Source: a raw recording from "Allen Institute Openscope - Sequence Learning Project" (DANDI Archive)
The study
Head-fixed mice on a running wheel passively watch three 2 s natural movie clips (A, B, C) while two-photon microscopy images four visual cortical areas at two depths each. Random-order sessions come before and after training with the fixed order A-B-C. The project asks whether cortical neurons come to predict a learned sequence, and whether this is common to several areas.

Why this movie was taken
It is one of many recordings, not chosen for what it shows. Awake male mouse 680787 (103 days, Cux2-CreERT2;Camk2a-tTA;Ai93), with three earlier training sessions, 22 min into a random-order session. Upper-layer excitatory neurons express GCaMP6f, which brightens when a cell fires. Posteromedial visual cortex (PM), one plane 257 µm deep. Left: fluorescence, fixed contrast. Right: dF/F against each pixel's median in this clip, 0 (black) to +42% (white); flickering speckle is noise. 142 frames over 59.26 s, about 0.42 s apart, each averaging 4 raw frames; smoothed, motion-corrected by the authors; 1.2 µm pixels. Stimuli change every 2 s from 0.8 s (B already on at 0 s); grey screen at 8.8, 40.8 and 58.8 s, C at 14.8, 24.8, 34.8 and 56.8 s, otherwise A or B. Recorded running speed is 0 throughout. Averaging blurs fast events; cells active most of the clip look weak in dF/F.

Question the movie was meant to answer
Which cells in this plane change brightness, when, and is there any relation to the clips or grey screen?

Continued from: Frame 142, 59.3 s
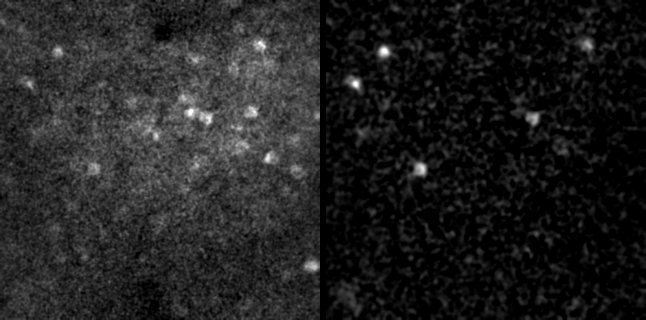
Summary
Layer 2/3 pyramidal neurons in PM receive visual and local input. Their spikes admit calcium, GCaMP6f brightens, and the signal fades as calcium is cleared, so each bright soma reports recent firing. For about 47 s firing was sparse and staggered, averaging about one clearly active soma per frame: strong single-cell events (0.4–0.8, 6.7, 29.8, 30.3, 34.5, 38.7 s), and near-silent lulls both in grey screen (9.7 s) and during clips (4.2, 16.0, 36.1 s). Several steadily bright somata changed little.

From about 47 s activity rose to five or six active somata per frame. Three cells stayed active through much of one B clip (47.1–48.8 s). Then, over four consecutive showings of A, the upper neuron (from 49.2 s) and the ring-shaped neuron (from 50.0 s, with its processes lit) were prominent at about 50.0, 52.1, 54.2 and 56.3 s with changing partners. From the second showing on, a second group followed near each clip's end. Both lead cells quietened during C, and by 59.3 s, 0.5 s into grey, a different group was active. The mouse did not run, so running cannot explain the shift. Small movements or arousal could: in other recordings, up to 47% of excitatory visual cortical neurons, including those in PM, were co-active with fidgets in passively viewing mice [PMC9512619].

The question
Partly. The movie shows which cells changed and when, but it does not prove a link to stimuli. The best candidate is the upper neuron, which rose 1.2–1.5 s into four consecutive showings of A and not in C. It was silent in the seven earlier A showings, so a scene in A cannot drive it reliably. In another recording of the same plane a day earlier, during A-B-C training, it rose 0.4 and 1.3 s into one of ten A showings, with the ring-shaped neuron joining at 1.3 s. That resembles the first A of the run here and hints at intermittent, state-dependent A drive. Spontaneous recurrence near 2 s fits almost as well, because the same clip repeated every 2 s. The cells active in B at 47–49 s ignored the twelve earlier B showings, and a mid-field soma fired in A, B and C. Clip changes evoked no reliable population response. C was near-silent 1.2–1.3 s after onset at 16.0, 26.1 and 36.1 s, but other clips had lulls too. The first two grey screens were nearly empty once earlier calcium had decayed (the cell bright at 41.2 s had fired as grey began), but lulls this deep also occurred with clips on, and cells were active 0.5 s into the third. A grey effect is possible, not shown.

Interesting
1. Firing order repeated across successive A showings: upper and ring-shaped neurons (about 220 µm apart) at 1.2–1.5 s, then an upper and a lower-left soma from about 1.7 s into the next clip (52.5–53.0, 54.6–55.1, 56.7 s). Population patterns in the four showings correlated at 0.57–0.84 with each other but about zero or below with earlier A showings; cells that were simply active throughout add to this. Confidence in the recurrence is fairly high, in its cause low. Test: find isolated and repeated A showings across the session, and ask whether the order appears only in A, in grey, or with face movement and pupil size.

2. The ring-shaped neuron's processes lit during bursts and faded before its soma. They are probably proximal dendrites invaded by back-propagating spikes, with faster calcium clearance; weaker signal sinking into noise could mimic this. Confidence is moderate. Test: fast imaging of soma and dendrites with a structural marker, ideally with electrical recording.

3. Diffuse fluorescence jumped by up to 4% between frames, together across the field, and was also higher after 47 s along with somatic firing. Contrast of unchanging structures varied with it, so the fast part may be brief tissue motion; neuropil activity or arousal could add the slower part. Confidence in the fluctuations is high, in a neural origin low. Test: compare pupil size, a calcium-insensitive marker and estimated axial motion.

